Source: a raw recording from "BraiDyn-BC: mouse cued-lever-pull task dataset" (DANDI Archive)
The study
25 water-restricted, head-fixed mice were imaged over 15 sessions while learning to pull a lever with the right forelimb within 1 s of a tone and hold it for water. The collection asks how cortex-wide activity relates to movement and to behavioural change during learning.

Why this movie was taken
It is one excerpt of many, not chosen for its content: training day 8, female VG1-GC#129 (VGluT1-Cre::Ai162, 165 days old), awake. GCaMP6s in excitatory neurons reports population calcium, not single cells, through the intact skull. Olfactory bulbs at top, visual cortex at bottom, left hemisphere on the left (orientation not guaranteed). Left panel: blue-excited fluorescence, fixed contrast. Right panel: blue minus violet dF/F against each pixel's 25th percentile in this clip, -5.1% (black) to +22.4% (white); some vessel signal may remain. 199 frames, about 0.3 s apart, 0-59.4 s; each averages 9 raw frames, so faster changes are blurred. Spatial scale not recorded. Tone with successful pull at 3.8 s, water at 4.3 s. Lever bouts recur throughout (longest 4.3-7.4 s; also e.g. 25.8-27.3, 30.1-32.4, 40.0-41.9 s). Licks mainly 4.0-7.4 and 39.9-40.6 s. Load-sensor movement is highest at 40-42 s and 58-60 s.

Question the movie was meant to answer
Where and when does dorsal cortical activity change, if at all, around the tone, water, lever pulls, licking and body movement?

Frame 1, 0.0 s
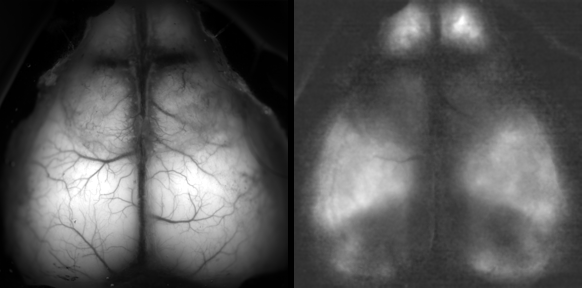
Through the intact skull we see the dorsal cortex of both hemispheres, with the olfactory bulbs in front. Excitatory VGluT1 neurons carry GCaMP6s, so brightness in the dF/F map reports the pooled calcium of many cell bodies, dendrites and axons, smoothed by the sensor's slow decay. Sensory input reaches the cortex through thalamus, and frontal motor areas and parietal sensory areas exchange signals through long-range connections, with the callosum coupling the hemispheres. The experiment asks how this network changes when a thirsty mouse hears a tone, pulls a lever with its right forelimb and licks for water. Left forelimb cortex would be expected to lead the pull, while licking and body movement should engage both sides.

The tone is still 3.8 s away, yet the cortex is already active, and so is the mouse: the lever record shows a brief pull at 0.2 s and the load sensor reads about 1.5 times the session average over the first 2 s. Both parietal regions, probably somatosensory cortex including barrel and limb fields, stand 11-13% above their baseline, and so do the bulbs. Frontal and midline cortex and central visual cortex sit near baseline, with weaker activity along the posterior-lateral visual margin. The near symmetry suggests that whole-body, facial and respiratory movement accompanies this uncued pull, rather than a one-sided forelimb command alone, though a clip that opens in mid-movement cannot show which came first. Residual vessel contrast cautions that hemodynamics may contribute slightly.

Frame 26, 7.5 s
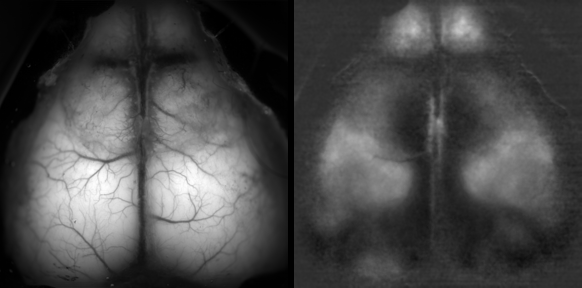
Around the rewarded pull, the cortex switched from a posterior-weighted state, through a brief midline and visual rise, to broad bilateral sensorimotor activity. Before the tone, medial parietal activity faded while a posterior-lateral visual focus flared near 2.4 s, strongest on the left. By 3.6 s the lateral parietal cortex, probably barrel field, and that visual focus both stayed active, and the bulbs had dipped below baseline, perhaps reflecting altered sniffing.

Between tone and pull, from 3.9 to 4.2 s, retrosplenial and medial frontal cortex rose from about 2% to 7-8% and left visual cortex also stepped up, which could reflect the tone, preparation or the first licks at 4.0 s. Limb and face cortex then climbed steeply from 4.2 s as licking and the lever bout began, peaking near 18-19% by 4.8-5.1 s, with weaker lateral frontal recruitment. The near symmetry fits licking, whisking and postural feedback added to the right-forelimb pull; no left-sided lead is resolved. As the lever bout and licking ended, parietal activity declined but stayed raised, while medial frontal and visual cortex darkened, through reduced firing or imperfect blood correction. The bulbs recovered. The bright midline follows the sagittal sinus and its branches and appeared abruptly with the bout, so it probably reflects blood or brain movement rather than neurons.

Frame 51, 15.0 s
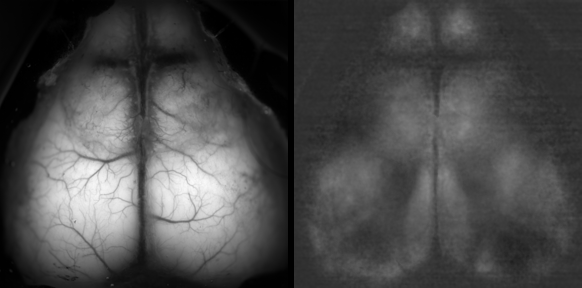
With licking over, the cortex does not settle to one resting level but alternates between two largely bilateral patterns, and the swings line up with small lever movements. By 8.7 s lateral sensorimotor cortex had dropped below baseline, leaving a small medial parietal patch, probably limb or trunk cortex. Barrel-field, visual and medial frontal areas then rose together at 9.9 s, and somatosensory cortex filled by 10.8 s, after a 0.2 s pull and licks at 10.4 s. Near 12.3-12.6 s the pattern inverted: lateral cortex went very dark while medial frontal and retrosplenial cortex stood out along the midline. The next short bout began at 12.7 s, and limb cortex returned by 13.2-13.5 s as that midline strip faded. Now retrosplenial and medial frontal cortex are active again, alongside moderate lateral parietal activity, just as a third bout starts at 15.1 s.

Cingulate and retrosplenial cortex are coupled in a default-mode-like network in awake rats (PMC3220684). Here the midline phase seems to come just before or as the mouse moves and the body-sensing phase just after, so these swings probably reflect movement cycles rather than rest alone. Delayed blood-volume changes may deepen the lateral darkening. The bulbs were dimmest around 9.9-10.2 and at 12.6 s, before movement, perhaps through changed sniffing.

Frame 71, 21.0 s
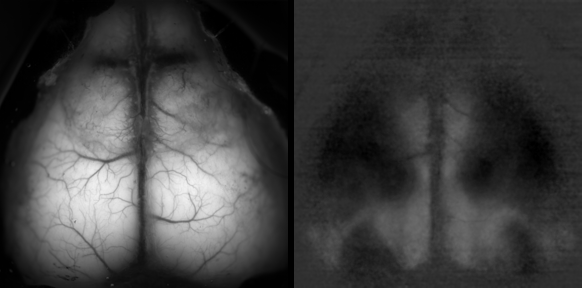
The cortex keeps trading activity between somatosensory and midline-posterior areas. No tone or water falls in this interval, but the mouse pulls the lever on its own at 15.1-15.6 and 18.6-19.2 s. Both parietal somatosensory fields were strongly active at 15.9 s, just after the first pull, while retrosplenial cortex was quiet. By 17.1 s this had inverted, and retrosplenial, medial frontal and visual cortex climbed together to a peak at 18.3 s, immediately before the second pull, with visual cortex strongest on the left. Somatosensory cortex rebounded at 18.9 s over a diffuse rise, then faded.

The earlier two-pattern description now looks too simple: visual cortex stayed active at 20.1 s without retrosplenial cortex, and now retrosplenial and medial frontal cortex are moderately active while central visual cortex is low. Visual areas therefore couple to the midline network only at times, perhaps as arousal or visual input changes.

The bulbs were bright at 15.9 and 18.9 s and dim at 18.0 and 21.0 s, tracking somatosensory cortex, as linked sniffing and whisking would predict, though 9.9 s did not fit. The lateral darkening may include delayed blood-volume change. Midline rise before the pull and body-sensing rise after it would fit preparation or attention followed by movement feedback, with shared brain-state or callosal drive keeping most areas symmetric.

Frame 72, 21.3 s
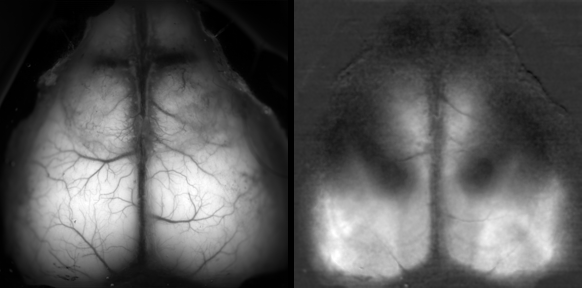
Excitatory neurons across both visual cortices have become active together within one 0.3 s step. Central visual cortex, low a moment ago, is now among the most active regions, with foci along its posterior-lateral margin that probably include higher visual areas. Retrosplenial and medial frontal cortex rise too, less strongly, while medial parietal limb or trunk cortex stays low and lateral frontal cortex remains near or below baseline. This selective pattern argues against a uniform light change or blanket arousal. Blood volume usually changes more slowly, so neuronal calcium is the likelier source; faint skull outlines suggest slight movement, but that would not produce such broad, area-shaped activation.

The pattern resembles 18.0-18.3 s, again with dim bulbs, supporting intermittent visual–midline coupling. That earlier burst came just before a pull, and the lever record shows another bout 0.9 s after this one, so preparation or a change of attention is possible. No tone or water is due. An eye movement could also trigger it, since saccade-responsive neurons occur across mouse visual cortex (PMC10506534), as could a blink, unrecorded visual input or a spontaneous thalamocortical event. Callosal or shared thalamic drive could keep the hemispheres together; the frames cannot separate these.

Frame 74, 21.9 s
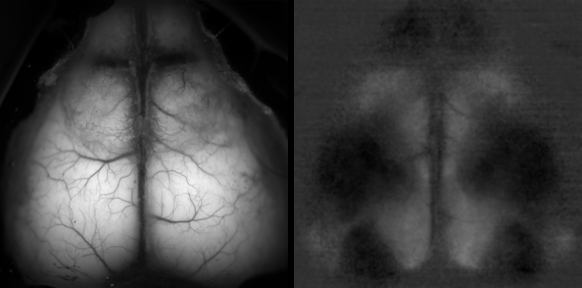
The visual burst has already ended: within 0.6 s excitatory activity in visual cortex fell from among the strongest on the map to slightly below baseline at its core. At 21.6 s the decline was widespread, deepest in paired central patches, probably primary visual cortex, while the posterior-lateral rim held on slightly longer. Blue-excited fluorescence over visual cortex fell by about 18 percentage points in the same two steps, so the violet subtraction does not create the drop.

Retrosplenial and medial frontal cortex weakened but remain modestly active, and anterior lateral frontal cortex, probably secondary motor, has risen slightly. Both somatosensory fields have darkened further, so this is not uniform shutdown. Thalamic drive probably stopped, perhaps with recurrent inhibition curtailing firing.

GCaMP6s usually decays over roughly this time or longer, so the fall is fast for the sensor. The blood correction shifts these values by only a few points, so neurons remain the main source of the swing; the shallow dip of 1-2% below baseline is small enough that residual blood signal could contribute to it.

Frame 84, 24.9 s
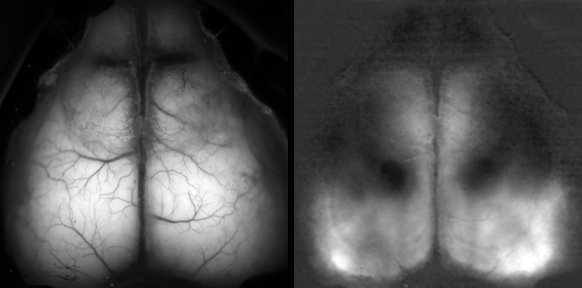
The cortex has run through another full exchange between body-sensing and visual–midline networks, ending in one of the strongest visual activations so far. Visual cortex rebounded by 22.2-22.5 s, strongest at its left posterior-lateral edge. As the mouse pulled the lever from 22.2 to 23.2 s, somatosensory activity built along an oblique band, probably limb and face cortex partly skirting the barrel field, and peaked near 23.1-23.4 s with bright bulbs while midline cortex fell. This fits feedback from the pull together with linked sniffing and facial movement.

At 24.0 s the hemispheres diverged: a right posterior parietal focus, perhaps posterior barrel field, stayed active while left visual cortex was very dark. The earlier emphasis on symmetry therefore needs tempering, since callosal or shared drive does not always keep the sides matched.

By 24.9 s visual, retrosplenial and medial frontal neurons surged together, while medial limb cortex and the bulbs stayed low. A lever bout begins about 0.9 s later, the same delay as between the 21.3 s burst and the 22.2 s pull, so a link to preparation gains support, although an eye movement or shared arousal remains possible. Vessel edges suggest slight brain movement, too local to explain the surge.

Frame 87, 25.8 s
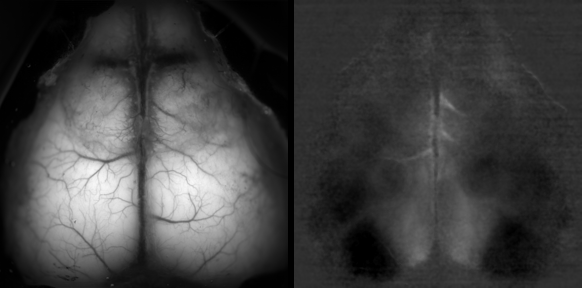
The visual-midline surge has collapsed just as the listed lever bout begins, with primary visual cortex probably leaving first. Activity was already weaker by 25.2 s. By 25.5 s both central visual cores had fallen below baseline while their posterior-lateral rim lingered, and now that rim has dropped too. Retrosplenial cortex stays modestly active, whereas medial frontal cortex has nearly returned to baseline. This repeats the core-first decline after 21.3 s, suggesting a recurring circuit sequence: thalamic drive probably ends while inhibition curtails visual firing. Blue-excited fluorescence fell with almost the same size and timing, so the blood correction explains little of it.

Lateral frontal and medial limb cortex, dark at 25.5 s, have lifted toward baseline along with the bulbs, perhaps an early turn toward a movement-related state. Left forelimb cortex shows no clear lead, although averaging and slow GCaMP6s could hide a brief one. Newly bright midline vessels suggest that movement at bout onset shifted the brain or its blood flow, so they are not evidence of neuronal firing.

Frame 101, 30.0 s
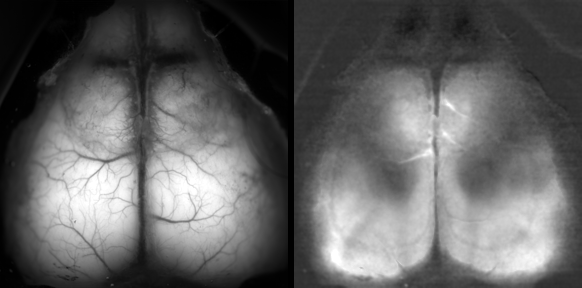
During the lever bout, excitatory activity contracted to the body-sensing map. By 26.4 s most of the cortex lay below baseline while the bulbs rose. By 27.3 s a paired oblique band, probably limb to face cortex, stood out between dark visual and medial frontal areas. It faded from 27.9 s, just after the bout ended, consistent with movement feedback. Its near symmetry, despite a right-forelimb pull, suggests postural or whole-body input. The bulbs again tracked the band, supporting linked sniffing.

The network then inverted in stages. Frontal cortex and the visual margin rose by 28.5 s as the bulbs fell, and medial frontal and retrosplenial cortex strengthened by 29.4 s while limb cortex went very dark. Medial frontal and retrosplenial cortex had reached 11-12% by 29.7 s, before the pull; now they peak at 15-16% and visual and lateral posterior cortex have surged too, as the 30.1 s bout begins. Like the bursts at 18.3, 21.3 and 24.9 s, this one comes within a second of the next pull, which makes preparation plausible but does not prove it. In mice making self-paced lever pulls, activity across motor, limb and retrosplenial cortex changes seconds before the pull, less so in visual cortex (PMC9671502). Bright vessel edges indicate some brain shift, which cannot explain such area-shaped activity.

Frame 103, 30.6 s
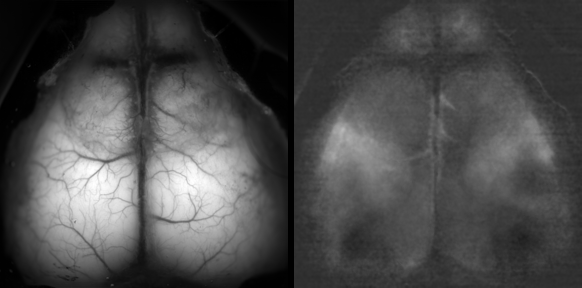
As the listed bout begins, excitatory activity passes from visual-midline cortex to the body-sensing map. By 30.3 s the surge had largely collapsed, with both central visual cores dimming most while their posterior-lateral rim lingered. This third core-first decline strengthens the case for a recurring circuit sequence, probably withdrawal of thalamic drive plus inhibition. So large a loss within 0.3 s, from about 16% to 5% in visual cortex, is fast for GCaMP6s, but blue-excited fluorescence fell just as far, so blood correction is not the main cause.

Somatosensory recruitment was staged too: a far-lateral strip, probably face or mouth cortex, lit first in both hemispheres, and by 30.6 s activity extended medially along the oblique band into presumed limb cortex, partly sparing the barrel field, most clearly on the right. The bulbs rose in step, again fitting linked sniffing and facial movement. The left-right difference lies in the face strip, about 12% on the left and 8% on the right, whereas presumed limb cortex is nearly equal on the two sides. Right-forelimb feedback therefore does not stand out, and the early bilateral strip suggests the face or whole body moved as well.

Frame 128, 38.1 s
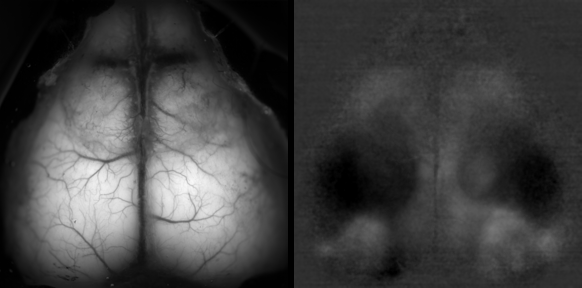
Limb cortex activity does not simply follow the lever. By 31.8 s, still within the bout, both presumed limb areas had gone dark while far-lateral face or mouth cortex (strongest on the left), lateral posterior cortex and central visual cortex were active. The limb-to-face band was back at 32.4-32.7 s, as the bout ended, and had faded again by 33.3 s. A static hold may give limb cortex little feedback, with posture or release driving it, so movement of the limb seems to matter more than holding.

Retrosplenial and medial frontal cortex rose together at 33.9-34.2 s without strong visual activity. The band then returned with the next short pull at 35.4 s, peaking near 35.7-36.0 s. A second pull from 36.6 to 37.1 s came with a broader rise, including visual cortex, when bright vessels suggest brain movement or blood change as well. Now barrel-field cortex is deeply dark, a faint right limb patch persists, and visual and anterior frontal cortex are modestly active. Bulbs stayed bright with face cortex at 31.8 s even when limb cortex was dark, favouring a link to sniffing and facial movement over limb use.

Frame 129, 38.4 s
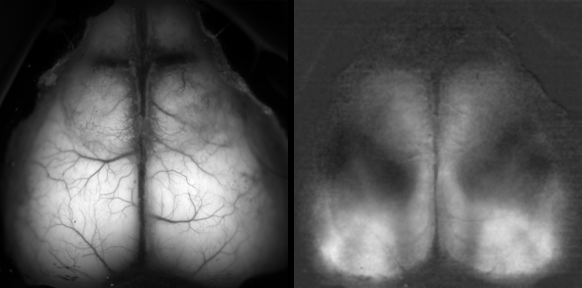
Excitatory neurons throughout both visual cortices have surged together within one 0.3 s step, in another visual-midline burst. The rise builds on modest visual foci already present at 38.1 s and now fills nearly all of visual cortex, brightest at the left posterior-lateral edge, probably in higher visual areas. Retrosplenial and medial frontal cortex join as continuous strips along the midline, less strongly, while the bulbs stay near baseline.

Barrel-field cortex has lifted from its deep low, whereas presumed left limb cortex remains dark and the faint right limb patch no longer stands out. Somatosensory cortex is therefore not simply suppressed as a block while the visual-midline network is active. Shared thalamic or neuromodulatory drive probably recruits both hemispheres.

The next listed bout is 1.6 s away, longer than before the earlier pulls, which weakens a tight link to preparation. Fine vessel edges suggest slight brain shift, too local to explain this surge.

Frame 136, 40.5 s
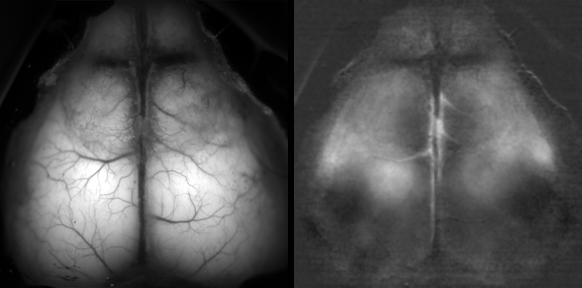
The cortex repeated its visual-midline burst, then switched to a licking-and-pulling state. After 38.4 s visual activity fell core-first while retrosplenial and medial frontal cortex outlasted it, so the two parts of this network can disengage separately. Visual cortex surged again at 39.6 s, with limb cortex quiet and the bulbs very dark, and collapsed by 39.9 s as licking began. Because this second surge came 0.4 s before the bout, my remark that timing weakened a preparation link needs tempering: most bursts so far have preceded a pull by less than a second.

Lateral frontal cortex had already risen on both sides by 39.3 s, about 0.6 s before the first lick, while face cortex stayed low until 39.9-40.2 s. Frontal activity leading orofacial sensory activity would fit a motor plan followed by feedback; most neurons recorded in the anterolateral face and mouth motor field of other mice change firing before spontaneous licks (PMC10255067). The bulbs recovered with the face. By 40.5 s a presumed limb patch had joined, clearly stronger on the left (about 14% against 8%), the best match yet to right-forelimb feedback. Posterior-lateral cortex, probably barrel field, stayed dark, so body-sensing areas are recruited selectively. The bright midline vessels coincide with strong body movement and probably reflect brain shift or blood change.

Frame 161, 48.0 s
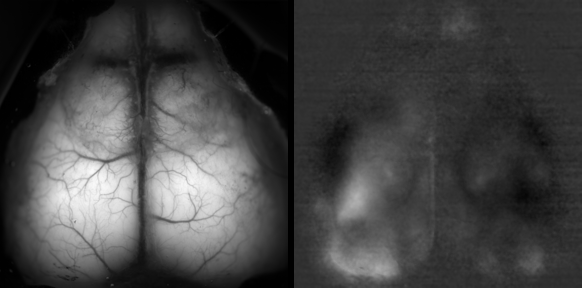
As the lever bout and strong body movement run on, excitatory activity fills the body-sensing map: by 41.7 s limb and face cortex are strongly active on both sides, the limb patch still stronger on the left, and the bulbs very bright. Limb cortex stays active at 42.9 s, after the listed bout, joined by visual-margin foci, so posture or lingering calcium probably contributes. The midline vessels had already lost their brightness, suggesting a brief shift or blood change rather than a signal of ongoing movement.

The network then inverted gradually: limb cortex and bulbs darkened by 44.4 s, and retrosplenial, medial frontal and visual cortex rose to 45.6 s, just before a short pull at 45.8-46.2 s with licks at 46.0 s. Limb and face cortex came back with that pull, by 46.2 s, and the bulbs peaked slightly later, at 46.8 s.

Now, nearly 2 s after the pull, the hemispheres diverge sharply. Left posterior parietal cortex, probably barrel field, and the left posterior-lateral visual margin are active, while the right barrel field is dark; the asymmetry had been growing since 47.4 s. This roughly mirrors 24.0 s, which also followed a pull. Right-sided whisker contact or asymmetric whisking could drive it, as could local spontaneous activity; callosal coupling evidently does not enforce symmetry.

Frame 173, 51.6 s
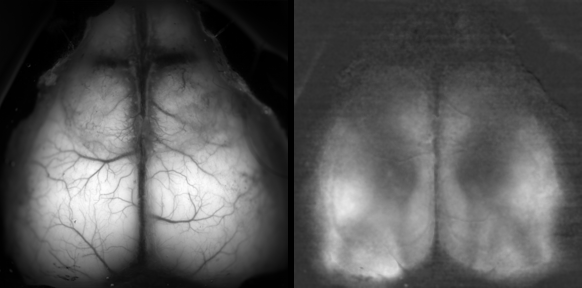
The body-sensing map was rebuilt from its whisker side inward and dismantled in the reverse order. The left-right mismatch shrank over about a second rather than ending at once: the left parietal focus eased only from 11% to 7% by 48.3-48.6 s, the right side climbed out of its low from 48.6 s, and the left still led at 49.2 s. Presumed barrel cortex was then lit on both sides while limb cortex stayed low. A brief pull came at 49.6 s, and by 49.8 s activity filled the barrel and limb fields, persisting through 50.4 s as the midline network quieted. Because barrel cortex rose before the pull and limb cortex mainly with it, whisking followed by limb and postural movement would fit, though whisking is not recorded here.

By 51.0-51.3 s activity was retreating toward the barrel field, and now limb cortex is a low gap beside it while retrosplenial, medial frontal and visual cortex have risen sharply. Barrel cortex remains strong, so the midline network opposes limb cortex more consistently than whisker cortex. The bulbs, still dark at 49.2 s, brightened only with the full map and faded with limb cortex, tempering my earlier view that they follow face cortex rather than limb cortex.

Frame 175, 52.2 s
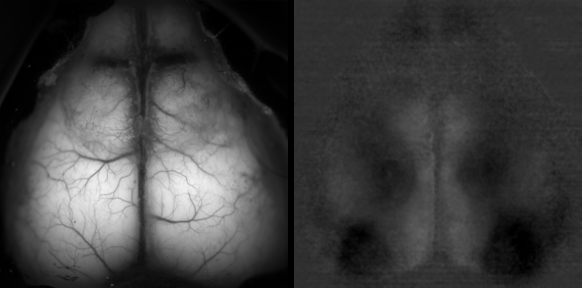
Visual and barrel cortex have dropped out of the burst within 0.6 s, leaving retrosplenial and medial frontal neurons as the most active. By 51.9 s paired visual cores, probably primary visual cortex, were already dimming below their surroundings, while the posterior rim and barrel fields remained moderately active. Now visual cortex is far below baseline, more extensively on the right, while barrel cortex has only fallen close to baseline.

This repeats the core-first visual decline and again shows the midline network outlasting its visual partner. Barrel cortex's lack of a similar undershoot suggests a visual-specific "off" phase, probably lost thalamic drive plus recurrent inhibition, rather than a blanket shutdown. The baseline is each pixel's 25th percentile and may include ongoing firing, so falling below it could partly mean silenced tonic activity. Blue-excited fluorescence dips about as far as the corrected signal, so the undershoot is not made by the subtraction, though the speed remains surprising for GCaMP6s. The bulbs have dimmed below baseline too, with limb cortex low, so their loose pairing continues.

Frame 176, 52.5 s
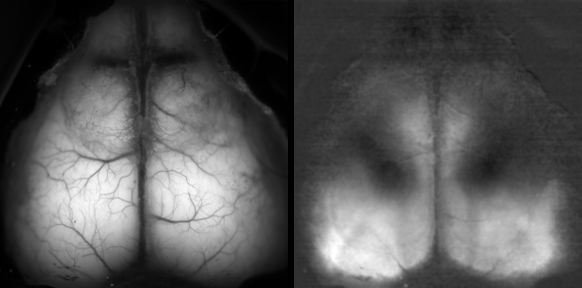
Visual cortex has rebounded from its silent phase into a new burst: excitatory neurons across both visual areas swung within 0.3 s from far below baseline to near the top of the range, strongest at the left posterior-lateral edge. Blue-excited fluorescence over posterior cortex also rose, and vessels cross the active tissue as dark lines, so neuronal calcium is the likelier source.

Burst, undershoot and rebound took about 0.9 s, much as at 21.3–22.5 s. Thalamic cells released from inhibition often fire rebound bursts, which could re-ignite visual cortex, but this sampling cannot resolve faster rhythms. Retrosplenial and medial frontal neurons bridged the visual gap and have now strengthened too. Limb cortex stays dark and barrel cortex is recruited mainly at its posterior border, so its participation at 51.6 s was not obligatory. The bulbs remain low.

The lever record shows the next bout 0.7 s away, at 53.2 s, so this burst joins those that came shortly before a pull; the first burst of the pair, at 51.3-51.6 s, came earlier, as at 38.4 s.

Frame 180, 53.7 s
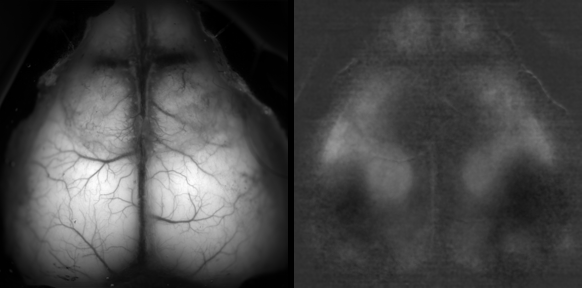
The cortex has handed activity from the visual-midline network to frontal motor and then body-sensing areas, as the mouse licked at 53.2 s and pulled the lever from 53.2 to 53.7 s. Visual cortex again faded core-first from 52.8 s, while retrosplenial strips outlasted it until about 53.4 s. No third burst followed, so any rebound mechanism is not self-sustaining here.

In the frame spanning movement onset, 53.1 s, anterior-lateral frontal neurons had risen on both sides while limb cortex and the bulbs were still dark. The far-lateral face or mouth strip and limb patches emerged at 53.4 s, and both are now clear, with the bulbs bright. Frontal cortex leading sensory cortex would fit a motor command followed by feedback, much as around 39.3-40.2 s; in other mice, neurons of the anterior-lateral face and mouth motor field change firing before spontaneous licks (PMC10255067). Briefly bright midline vessels at 53.4 s suggest brain shift as the movement began.

Barrel cortex stayed deeply dark, so the whisker-first build-up at 49.2 s is not a fixed route into the body-sensing state. The left limb patch is only slightly stronger (about 6% against 5%), weakly favouring right-limb feedback.

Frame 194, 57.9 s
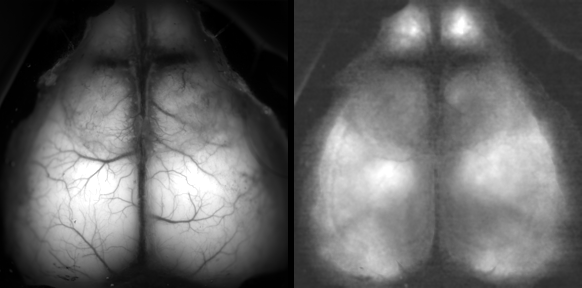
Excitatory activity has escalated from small body-sensing patches to a near cortex-wide rise, with a lever bout at 57.0-57.7 s and the period of strongest load-sensor movement (58-60 s) close behind. Frontal and face activity had gone by 54.3 s, isolating paired limb patches against deeply dark barrel and left visual cortex, and these had nearly faded by 55.2 s. The face-barrel-limb arc rebuilt by 55.8 s. At 56.4 s retrosplenial cortex rose modestly while limb cortex dropped but barrel cortex stayed modestly active, again showing that the midline network opposes limb cortex more than whisker cortex. No visual-midline burst like that at 52.5 s preceded this pull, so such a burst is not required for one.

Somatosensory fields then filled by 57.3 s, as the bout began, alongside visual foci but little retrosplenial activity, so visual neurons can join the body-sensing state too. Now left limb cortex peaks, somewhat above the right (about 20% against 17%), the bulbs are very bright, frontal cortex is raised, and retrosplenial and medial visual cortex lag. Feedback from the pull and body movement plus arousal-linked neuromodulation probably drives this. Blue-excited fluorescence brightened in parietal cortex as well, supporting calcium, though movement may contribute. The bulbs stayed active at 56.4 s without limb cortex, weakening that pairing.

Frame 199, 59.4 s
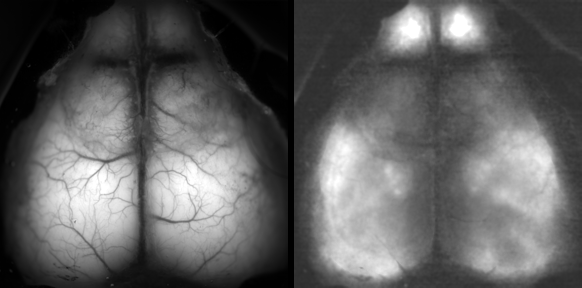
Sustained movement appears to hold the cortex in a body-sensing state, but the activity redistributes within it. The broad left limb-cortex peak at 57.9 s eased over about 0.6 s, from 20% to 16%, narrowing to small foci that persist to the end, perhaps separate limb or trunk representations. Far-lateral cortex, probably face and mouth with adjoining barrel field, strengthened on both sides by 58.5 s and has stayed high; a lick was recorded at 58.6 s. A brief limb volley followed by continuing whisking or facial movement would fit, while adaptation or inhibition could trim the limb response.

Retrosplenial and medial frontal cortex faded slightly, yet the left lateral visual margin strengthened, so visual neurons can remain engaged without the midline network leading. The near cortex-wide rise described at 57.9 s was therefore not a transient: averaged over the cortex, the signal stays at about 10-11%, close to its height after the rewarded pull, and only its balance shifts, from limb and frontal cortex toward face, barrel and lateral visual cortex.

The bulbs kept brightening as limb cortex fell, reviving the link to sniffing and face movement that I tempered at 51.6 s. Strong body movement makes blood or motion contributions possible, but the stable, area-shaped pattern favours calcium.

